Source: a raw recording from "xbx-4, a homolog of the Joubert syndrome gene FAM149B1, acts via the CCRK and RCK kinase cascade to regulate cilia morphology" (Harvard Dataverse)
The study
The authors filmed GFP-tagged XBX-4 in the cilia of amphid (head), phasmid (tail) and AWA (head olfactory) sensory neurons of live worms, in wild type and in dyf-18 mutants, to make kymographs and measure particle velocities. DYF-18 is the worm CCRK kinase.

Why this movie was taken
It is one of several dyf-18 mutant phasmid recordings, to set beside wild type. All recordings were deposited, including those filed as not moving or discarded; which group this one belongs to is not stated. It shows a live tail, full field, in one channel (488 nm). Grey is XBX-4::GFP, expressed from the xbx-4 promoter (promoter and tag order inferred from the file name). Dendrites and tissue autofluorescence may also be visible. Single plane, 230 frames, 0.301 s apart, 0 to 68.9 s; 512 x 512 px, 0.133 µm per pixel. No stimulus is recorded; age, immobilisation and body orientation are unknown. Lightly smoothed, fixed contrast, gamma 0.55, no bleach correction; the brightest spots may clip. The stack was probably motion-aligned, so shifting black borders and whole-image jumps or rotations can be artefacts.

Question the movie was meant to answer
Does XBX-4::GFP move along phasmid cilia in a dyf-18 mutant and, if so, in which direction and how fast?

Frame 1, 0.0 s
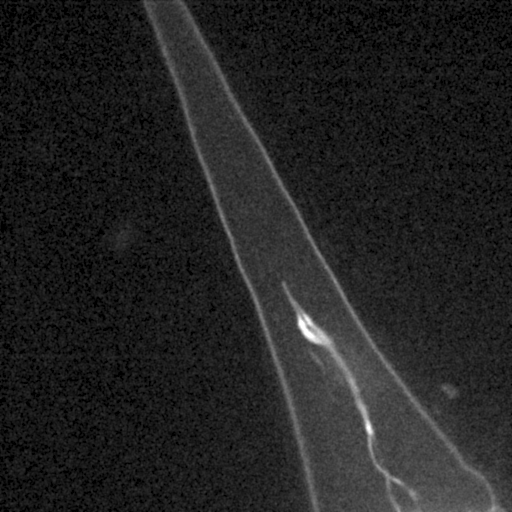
The system is the worm's phasmid sense organ, where the PHA and PHB neurons on each side of the tail send a dendrite backward and tip it with a cilium that reaches toward a pore in the cuticle. Cilia make no protein of their own, so kinesin-2 motors carry cargo out on intraflagellar transport (IFT) trains and dynein carries it back. In wild-type worms these trains move at roughly 0.7 to 1.3 µm/s, starting slower, near 0.5 µm/s, at the phasmid cilium's base (PMC9300729). DYF-18/CCRK acts with the MAK-type kinase DYF-5 to restrain cilium length and regulate IFT, and XBX-4 itself regulates DYF-18 (PMC9391949). The test here is whether XBX-4 still travels without DYF-18.

XBX-4::GFP fills the neuronal endings unevenly. Thin processes, probably dendrites, converge from the body side and continue as one thicker bundle. The protein is richest in a swollen stretch about 6 µm long, where at least two strands separate, then taper into a thin process of about 4 µm pointing at the tail tip. I read this as paired cilia with a shared distal course, though the exact ciliary base is uncertain and the body end of the swelling may still be dendrite. The enrichment could reflect stalled cargo or simply overlapping cilia. A smaller concentration lies farther back along the bundle, and a faint parallel streak may be the opposite phasmid, out of focus. One frame cannot show transport.

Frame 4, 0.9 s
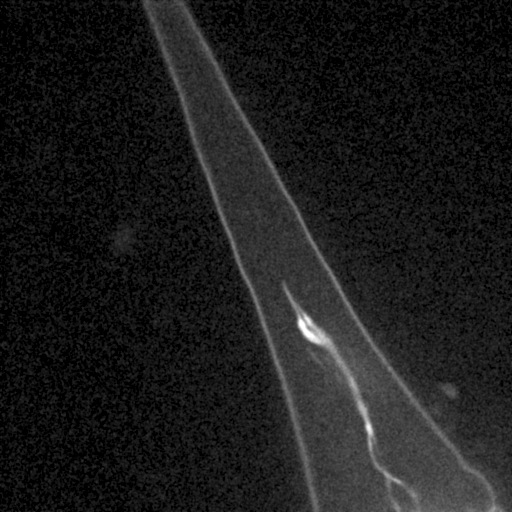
The phasmid endings hold their XBX-4 in place over this first second, with no discrete packet visibly leaving or entering the cilia. The protein keeps the same pattern: rich in the swollen, paired-strand stretch and thinner in the process toward the tail tip, whose end neither advances nor retracts. At wild-type IFT speeds a train would cover about 0.6 to 1.2 µm here, enough to see if it stood out. Trains could still be passing, because a few tagged molecules on a moving train are easily hidden against a large, overlapping resident pool, so this does not show that transport has failed without DYF-18.

The smaller concentration farther back in the dendrite bundle also stays put, which favours a persistent accumulation or a crossing of processes over a vesicle in transit. It looks slightly weaker, and one dendrite branch shows up more continuously, but slight focus differences could account for both.

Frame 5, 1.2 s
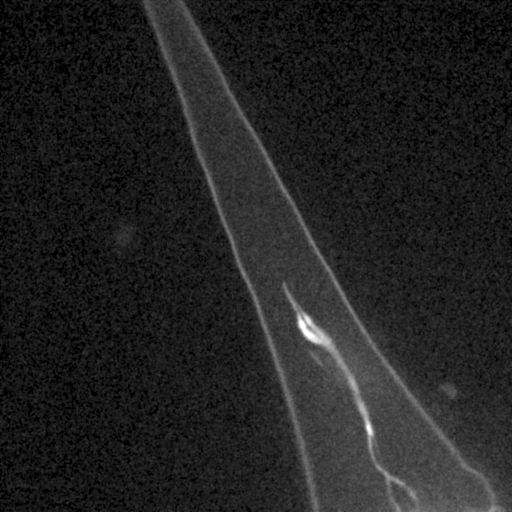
The phasmid endings still hold XBX-4 in the same places, and no packet can be followed along the cilia. The swollen paired-strand stretch and the thin process beyond it keep their lengths and their relative amounts of protein. This single 0.3 s step is a weak test, because a train at wild-type speed would move only about 0.2 to 0.4 µm, close to the optical resolution limit.

The accumulation farther back in the dendrite bundle looks bright and compact again at the same spot, so its slight weakening at 0.9 s was probably a focus or intensity fluctuation rather than XBX-4 leaving. A short, faint strand splits from the bundle just on the body side of it in both frames. That favours two dendrites meeting or crossing there, their overlap adding to the signal, although a local store of XBX-4 remains possible.

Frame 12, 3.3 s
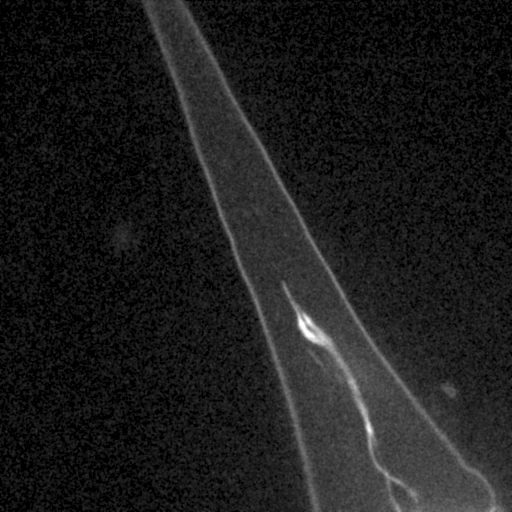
The phasmid endings keep their XBX-4 distribution for another 2.1 s, and I cannot follow any packet along the cilia in either direction. This is a stronger test than before: a train at wild-type speed would cover about 1.5 to 2.7 µm, a third or more of the thin process toward the tail tip. That process holds only modest XBX-4, so a heavily loaded train should stand out there, yet its signal stays smooth and its end stays put. Small or slow trains could still be missed, and a steady level could hide balanced delivery and return.

In the swollen stretch the gap between the two strands now looks a little clearer and the strands slightly less bright, which supports paired cilia lying side by side. Slight defocus or bleaching explains this better than XBX-4 leaving, because no neighbouring segment gains signal. The dendritic accumulation also looks a little weaker but has not moved, so it is not a vesicle travelling along the dendrite.

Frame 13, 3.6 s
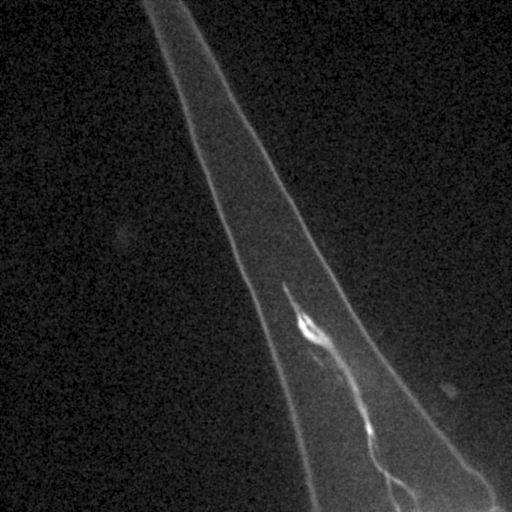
The phasmid endings did not visibly redistribute XBX-4 over this 0.3 s step. The paired-strand stretch stays the richest part, the thin process ends at the same point, and no packet separates from the steady signal. As between 0.9 and 1.2 s, a train at wild-type speed would shift only about 0.2 to 0.4 µm, so this adds little for or against transport without DYF-18.

The accumulation in the dendrite bundle is bright and compact again without having moved, and no matching deficit appears in the bundle on either side. Its dip at 3.3 s was therefore probably another focus or intensity fluctuation rather than XBX-4 leaving. One dendrite branch can also be traced farther toward the cell bodies, while the faint parallel streak looks more broken. Both fit a slight change in focal depth better than protein filling or leaving these processes within a third of a second.

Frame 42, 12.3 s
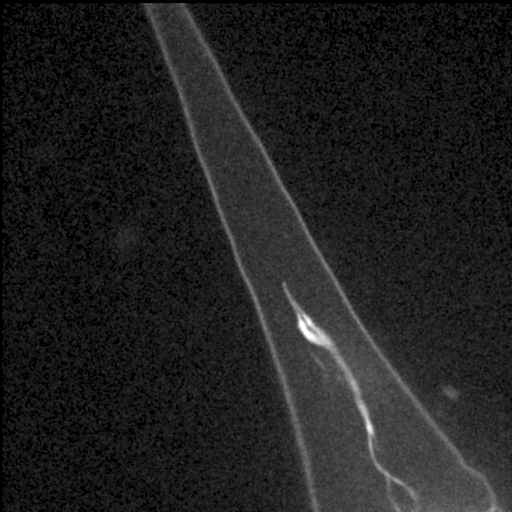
The phasmid endings hold their XBX-4 in the same arrangement for another 8.7 s, long enough for a wild-type-speed train to travel about 6 to 11 µm, roughly the length of the swollen stretch and thin process combined. A train could therefore have entered and run the whole visible length, yet I can follow no packet in either direction. Most of the visible XBX-4 is thus either resident or exchanged in balance. Dim or infrequent trains could still escape notice, so loss of transport without DYF-18 remains unproven.

The thin process toward the tail tip loses about a tenth of its signal over the interval, while its end stays put and the paired strands, the gap between them and the dendritic accumulation hold nearly steady. Bleaching would have dimmed all of these together, and no packet runs back out of the thin process, so its far end is probably tilting slightly out of focus. The faint parallel streak also weakens at its tailward end. Its thin, linear form fits another neuronal process, possibly from the opposite phasmid.

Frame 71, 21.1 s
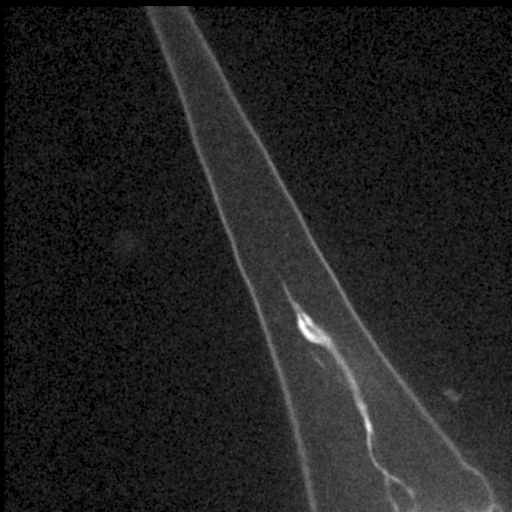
The phasmid endings still show no XBX-4 packet that I can follow in either direction, but the thin process toward the tail tip now carries a weaker signal, especially in its outer part. The fading is gradual, about a quarter of the signal since the start, and is lowest at about 20 to 22 s, while the end stays at the same place, so this is not evidence that the cilium shortened. Retrograde removal by dynein would be one explanation, but no peak moves back toward the swollen stretch. Bleaching is a poor explanation, because the swollen stretch, the dendrite bundle next to it and the tissue background have hardly dimmed; only the thin process and, by less, the dendritic accumulation have. A slight tilt of the far end out of focus fits this uneven dimming better than cargo leaving the cilium.

The swollen stretch remains the richest in XBX-4, and the gap between its strands persists unchanged, which supports separate neighbouring cilia rather than one filled swelling. At wild-type speed a train would cover roughly 6 to 11 µm in this interval. The persistent pattern therefore again points to a large resident pool, although dim trains without DYF-18 remain possible.

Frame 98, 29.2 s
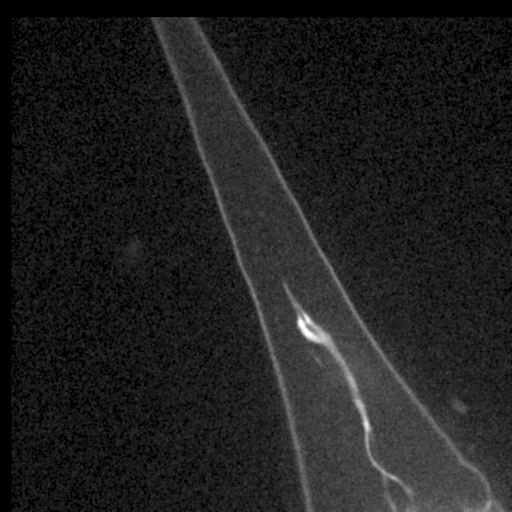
The phasmid endings keep their XBX-4 in the same compartments for another 8.1 s, with no packet that I can follow outward or back. A train at wild-type speed would cover about 6 to 11 µm here, so the unchanged pattern again points to a large resident pool, with dim or infrequent trains still possible without DYF-18.

The thin process toward the tail tip stops fading and partly recovers, most clearly in its outer part at about 24 to 26 s, and its end is unmoved. No packet or front brings this signal in from the swollen stretch. Steady cargo loss from the cilium therefore looks unlikely, and a small, reversible change in focus better explains both the dimming and the recovery. In the swollen stretch, the two strands remain separable, one holding more signal, as expected for neighbouring cilia with unequal XBX-4 or at different depths.

The tail has slid about 1.7 µm relative to particles outside the worm, and the dendrite bundle has shifted slightly sideways relative to the cilia. Slow drift or slight flexing of the live tail could thus also explain the weaker dendrite branch and faint parallel streak.

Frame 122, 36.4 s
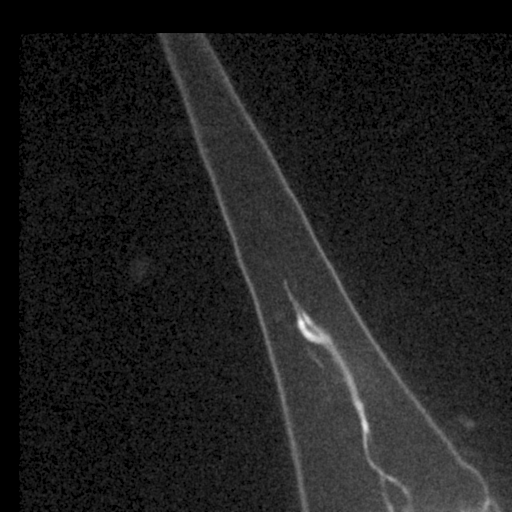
The phasmid endings keep XBX-4 in the same compartments for another 7.2 s, and I still cannot follow a packet in either direction. A wild-type-speed train would cover about 5 to 9 µm, most of the cilia's visible length. The thin process does lose signal here, by about a quarter, but its end holds position, so the cilium is neither growing nor shortening measurably. Both strands of the swollen stretch dim too, by about a fifth, while the dendrite bundle behind them dims by less than a tenth and the tissue around them not at all. Dimming that is strongest at the tailward end and weakest toward the body, with no packet moving back, suggests the cilia are tilting out of focus rather than bleaching or exporting XBX-4. Dim trains without DYF-18 remain possible.

The main movement is of the animal: the tail slides another 2.4 µm or so tailward past particles outside it, about 0.3 µm/s. The body-side dendrites shift slightly sideways together with the cuticle, so tail rotation or flexing explains this better than dendrites moving within tissue, and the same movement probably causes the dimming. The faint parallel streak strengthens as the cilia fade, probably because a neighbouring process at another depth has tilted into focus.

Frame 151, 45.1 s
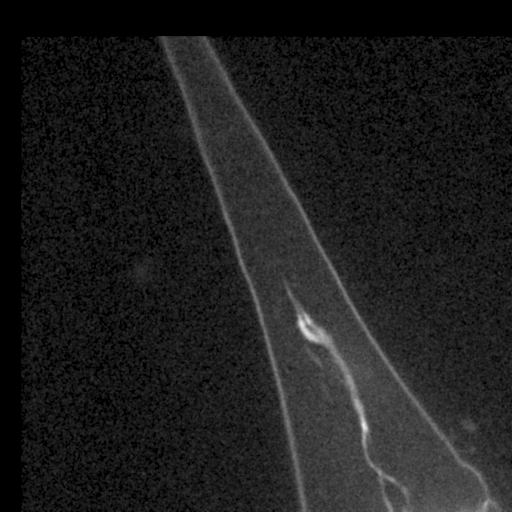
The phasmid endings keep XBX-4 in the same compartments for another 8.7 s, and I can follow no packet outward or back. A wild-type-speed train would cover about 6 to 11 µm, so one could have run the whole visible course; only dim or infrequent trains would fit what is seen. The swollen stretch, the thin process and the dendrite bundle all dim by roughly a tenth to a seventh, most of it before about 40 s, after which they hold level. The cilium's end holds position, no neighbouring segment gains protein and the tissue background stays steady, which favours defocus over bleaching or dynein carrying XBX-4 out.

At the tailward end of the swelling the strands still meet in a small fork before tapering, which supports side-by-side cilia sharing a distal course. The faint parallel streak extends farther toward the body, as expected of a neuronal process tilting into focus.

The animal has nearly settled: the tail slides only about 0.5 µm past outside particles, under 0.1 µm/s, so sliding is now a weaker explanation for missing a packet.

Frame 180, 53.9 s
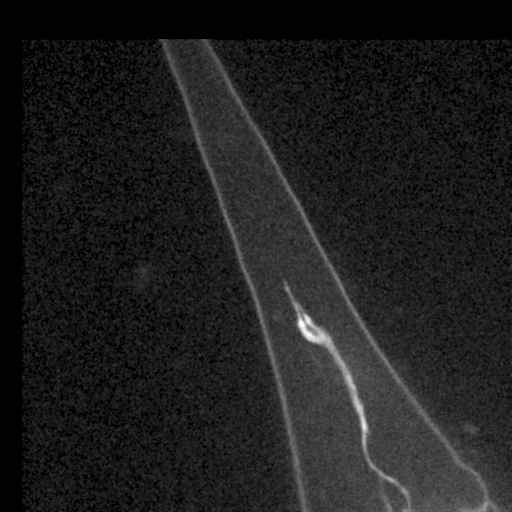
The phasmid neurons keep XBX-4 in the same compartments while the focal plane shifts through the live tail. From about 46.5 s the cilia and dendrite bundle blur and dim together, with the swollen stretch down by nearly half, and at 49.1 s they return within a single 0.3 s frame. A second step comes at 53.9 s, again within one frame, when the cilia brighten by more than a quarter and become sharper than at 45.1 s. Import by kinesin-2 could brighten the cilia, but it could not fill cilia and dendrites together in a third of a second, and no packet or front travels outward. The tissue background does not change at either step, so brighter illumination is unlikely too. Refocusing of the microscope, or a sudden jerk of the tail in depth, fits best. The parallel streak and one dendrite branch fade as the other branch strengthens, as expected of processes at different depths.

The thin process regains much of its signal with its end unmoved, so bleaching was not the main cause of its earlier dimming. The dendritic accumulation now barely stands out from the bundle, which favours a focus-dependent crossing over a large local store.

No train can be followed, although at wild-type speed one would cover 6 to 11 µm. The defocus weakens this test, so transport without DYF-18 remains unresolved.

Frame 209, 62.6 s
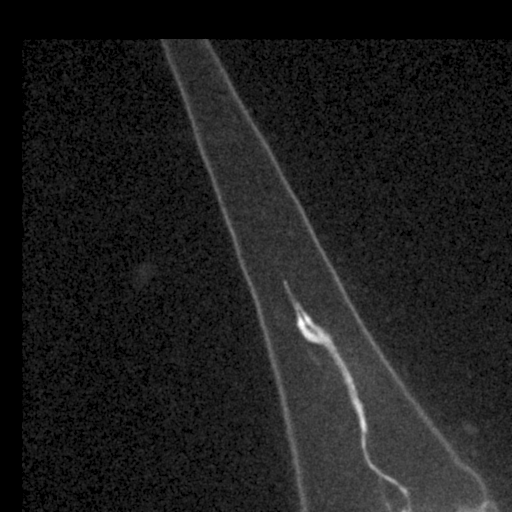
The phasmid neurons hold XBX-4 in the same compartments for another 8.7 s, and this is one of the cleaner tests so far, because the tail stays in focus and moves less than about 0.5 µm past particles outside it. A wild-type-speed train would cover about 6 to 11 µm and would need only 3 to 6 s to cross the thin process, yet no packet or front travels along it in either direction. Its end stays put, and the paired strands keep their shape and unequal brightness. XBX-4 is therefore probably mostly resident here, held in the cilia or at their bases, or exchanged too evenly to see. Dim trains without DYF-18 remain possible.

The weaker dendrite branch fades slightly while the main one stays strong, which fits a small depth change better than protein moving between them. The bundle still thins abruptly toward the body, as expected where one of two overlapping dendrites leaves the focal plane.

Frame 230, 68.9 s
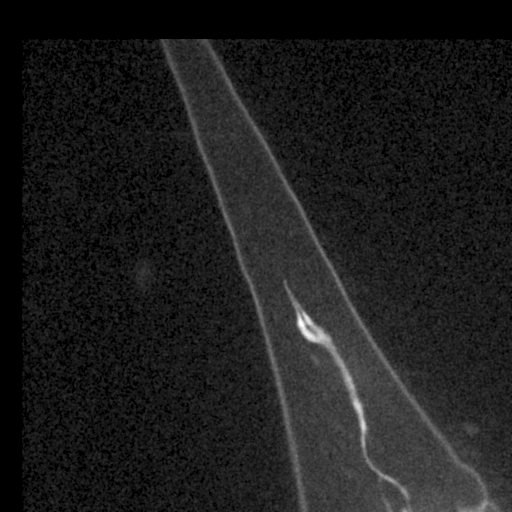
The phasmid neurons keep XBX-4 in the same compartments to the end of the recording, and I can follow no packet outward or back. A wild-type-speed train would cover about 4 to 8 µm in this 6.3 s, enough to cross the thin process. The tail barely moves and the paired strands stay resolved, so motion hides little. The cilium's end stays put to within about 0.2 µm, consistent with a length that is stable over a minute.

The dendritic accumulation no longer stands out at its old site. It has dimmed a little further, and an equally bright spot now lies about 3 µm nearer the cilia along the bundle. That second spot has not moved in or brightened; the old one has simply faded to its level. Two dendrites overlapping at slightly different depths explain this better than a store of XBX-4 travelling tailward.

Over the whole minute, a large resident XBX-4 pool fits best. These frames give no direction or speed, and dim trains could still run beneath that pool. This one recording alone cannot show that the stillness comes from losing DYF-18.

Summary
The phasmid organs sense chemicals through PHA and PHB neurons, whose dendrites run tailward and end in cilia. Cilia make no protein, so IFT motors normally carry cargo in and out; DYF-18 helps regulate that traffic and cilium length. In this dyf-18 mutant, XBX-4::GFP kept one pattern from 0 to 68.9 s. It was present along the converging dendrites, richest in a swollen stretch about 6 µm long with two strands, probably paired cilia, and weaker in a thin process of about 4 µm toward the tail tip. That process kept its end within about 0.2 µm, so there was no measurable growth or shortening. It dimmed by 21.1 s, partly recovered by about 25 s, then dimmed with the swollen stretch between about 30 and 40 s, as the tail slid (mainly 21 to 36 s). Cilia and dendrites blurred together at 46.5 to 49 s and came back in two single-frame steps, at 49.1 and 53.9 s, with the tissue background unchanged. Refocusing or a jerk in depth explains this, not import or export; bleaching accounts for at most a small lasting loss. A large resident XBX-4 pool, or balanced exchange, fits best.

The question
Partly. Position-against-time traces from every frame show no XBX-4 packet that can be followed toward the tip or back, so I can give no direction or speed. Regular trains each adding about 20% to the local signal of the thin process would have stood out; dimmer or rarer ones would not. A weak tipward bias near 0.8 µm/s at 14 to 45 s did not recur in the steadier 54 to 69 s, so I do not count it. The same analysis does find movement in two wild-type recordings, mainly toward the tip at about 0.5 to 1 µm/s. In two of three other dyf-18 recordings, XBX-4 creeps tipward at only about 0.2 µm/s, and no such track appears here. This movie therefore argues against prominent trains in this animal but does not show that XBX-4 cannot move without DYF-18; the other dyf-18 animals suggest it can, slowly. Measured velocities from more animals are needed.

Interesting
1. XBX-4 falls sharply where the swollen stretch meets the thin process (0.0 and 68.9 s). In phasmid cilia, doublet microtubules give way to singlets partway along (PMC4263411), and the singlet part and tip occupy roughly the outer 4 µm (PMC9300729), so XBX-4 may favour the proximal part. Wild-type XBX-4 is also richest about 7 to 8 µm from the tip and tapers outward, so this is not clearly a mutant effect. Overlap or a dendritic swelling could also contribute. Low to moderate confidence. Test with transition-zone and tubulin markers.

2. The two strands bow apart, rejoin, and differ in brightness throughout. PHA and PHB may hold different amounts of XBX-4, or lie at different depths. A gap between two strands also appears in one wild-type recording, so the bowing need not come from losing DYF-18. Moderate confidence in two strands, low in the cause. Test with cell-specific labels, z-stacks and electron microscopy.

3. A concentration about 11 µm back along the dendrites stays in place but varies with focus, barely standing out at 53.9 s and no longer by 68.9 s. Fixed dendritic spots also occur in wild type. It is probably a dendrite crossing rather than a local store; low confidence in a store. Test with a membrane marker and photobleaching, which would also measure exchange in the cilia.

